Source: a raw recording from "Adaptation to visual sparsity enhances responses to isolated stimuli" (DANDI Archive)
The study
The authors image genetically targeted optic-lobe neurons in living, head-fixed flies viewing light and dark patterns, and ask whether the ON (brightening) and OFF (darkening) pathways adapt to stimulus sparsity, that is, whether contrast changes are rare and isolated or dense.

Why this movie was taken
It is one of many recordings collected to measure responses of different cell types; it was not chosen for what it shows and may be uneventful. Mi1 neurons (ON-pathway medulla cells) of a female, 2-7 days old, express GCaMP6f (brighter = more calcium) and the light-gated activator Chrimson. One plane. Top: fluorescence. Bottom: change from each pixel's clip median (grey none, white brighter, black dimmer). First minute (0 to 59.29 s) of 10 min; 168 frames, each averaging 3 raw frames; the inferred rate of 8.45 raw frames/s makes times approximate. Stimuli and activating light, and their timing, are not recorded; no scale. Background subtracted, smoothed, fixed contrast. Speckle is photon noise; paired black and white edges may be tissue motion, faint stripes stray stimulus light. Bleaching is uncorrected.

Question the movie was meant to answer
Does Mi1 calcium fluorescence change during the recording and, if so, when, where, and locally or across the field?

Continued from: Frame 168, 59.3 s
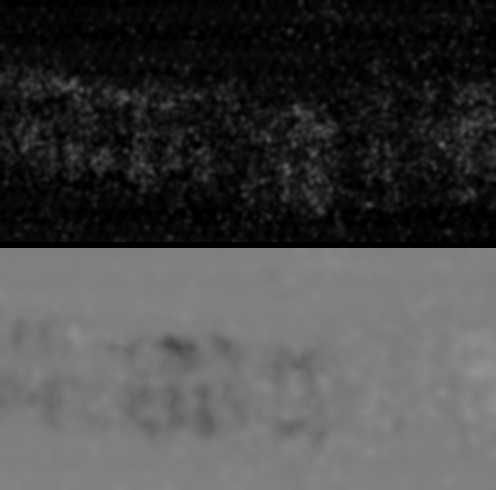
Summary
Mi1 neurons carry brightening signals, one cell per medulla column, so the band of arbors maps visual space. From other work, brightening relieves L1's glutamatergic inhibition, with GABAergic circuits contributing [PMC6845231]; Mi1 depolarises, and the calcium that enters lights GCaMP6f and drives transmitter release onto T4. Here, after a staggered episode at 0.4-1.8 s, calcium pulsed across the whole band seven times at about 2.0 s intervals, from 2.5 to 14.6 s, usually in both arbor strata of a column. It then rested from 16 to 22 s. A double-peaked broad response followed from 22.4 to 26.6 s. After a trough at 28 s, single columns responded, and two waves crossed the band, pair to edge at 34.4-35.5 s and edge to far end at 36.6-37.7 s. Further passages ran edge to far end at 43.7-45.1 s and, after a broad rise near 52.2 s, far end to edge at 53.6-55.2 s. Between episodes columns returned to about the same floor, so loss of drive suffices and added inhibition is not required. Bright features crossing visual space would explain the passages best. The minute ended in a lull, with weak activity at and near the far end.

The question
Yes, Mi1 calcium fluorescence changes throughout the minute, both locally and across most of the field. At 12.4 s, in one of the regular pulses, columns from the bright edge through the centre are raised together; at 34.8 s the outlying pair leads as the centre joins; at 44.4 s pair and gap columns are bright while the edge is near median. At 59.3 s central arbors lie below median. These patterns, with the tissue beyond the band near baseline, make movement or bleaching poor explanations for the main rises. The movie answers when and where clearly. For cause, one Mi1 recording from a fly without Chrimson shows the same order of seven pulses, rest, broad and travelling responses, about 1 s later. Visual drive is therefore sufficient, although a Chrimson contribution cannot be excluded, and adaptation to sparsity cannot be tested without the stimulus.

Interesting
1. Activity passes between columns in both directions, with calcium clearing behind it (37, 44 and 55 s). This could be a moving feature, or ordered but separate contrast events. I am confident of the order, and fairly confident of the visual cause because the Chrimson-free fly also shows travelling responses at matching stages. Aligning them with the stimulus and mapping each column's receptive field would test this; repeating in darkness would test for spread between cells.

2. The 2.5 s pulse is larger than the six that follow, which are nearly equal. Mi1 could adapt after the first flash, but calcium left from the 0.4-1.8 s episode could add to it, and the Chrimson-free fly's first pulse is not larger. Confidence is low. Identical flashes after varied pauses, compared with identical Chrimson pulses, would separate input from intrinsic changes.

3. Both strata rise and fall almost identically, yet lower arbors sometimes gain more (centre at 25.2 s, edge at 36.9 s). This may be local calcium entry, or just focus and membrane in the plane. Confidence is low. Volumetric imaging with a calcium-insensitive marker, alongside voltage imaging, would distinguish these.

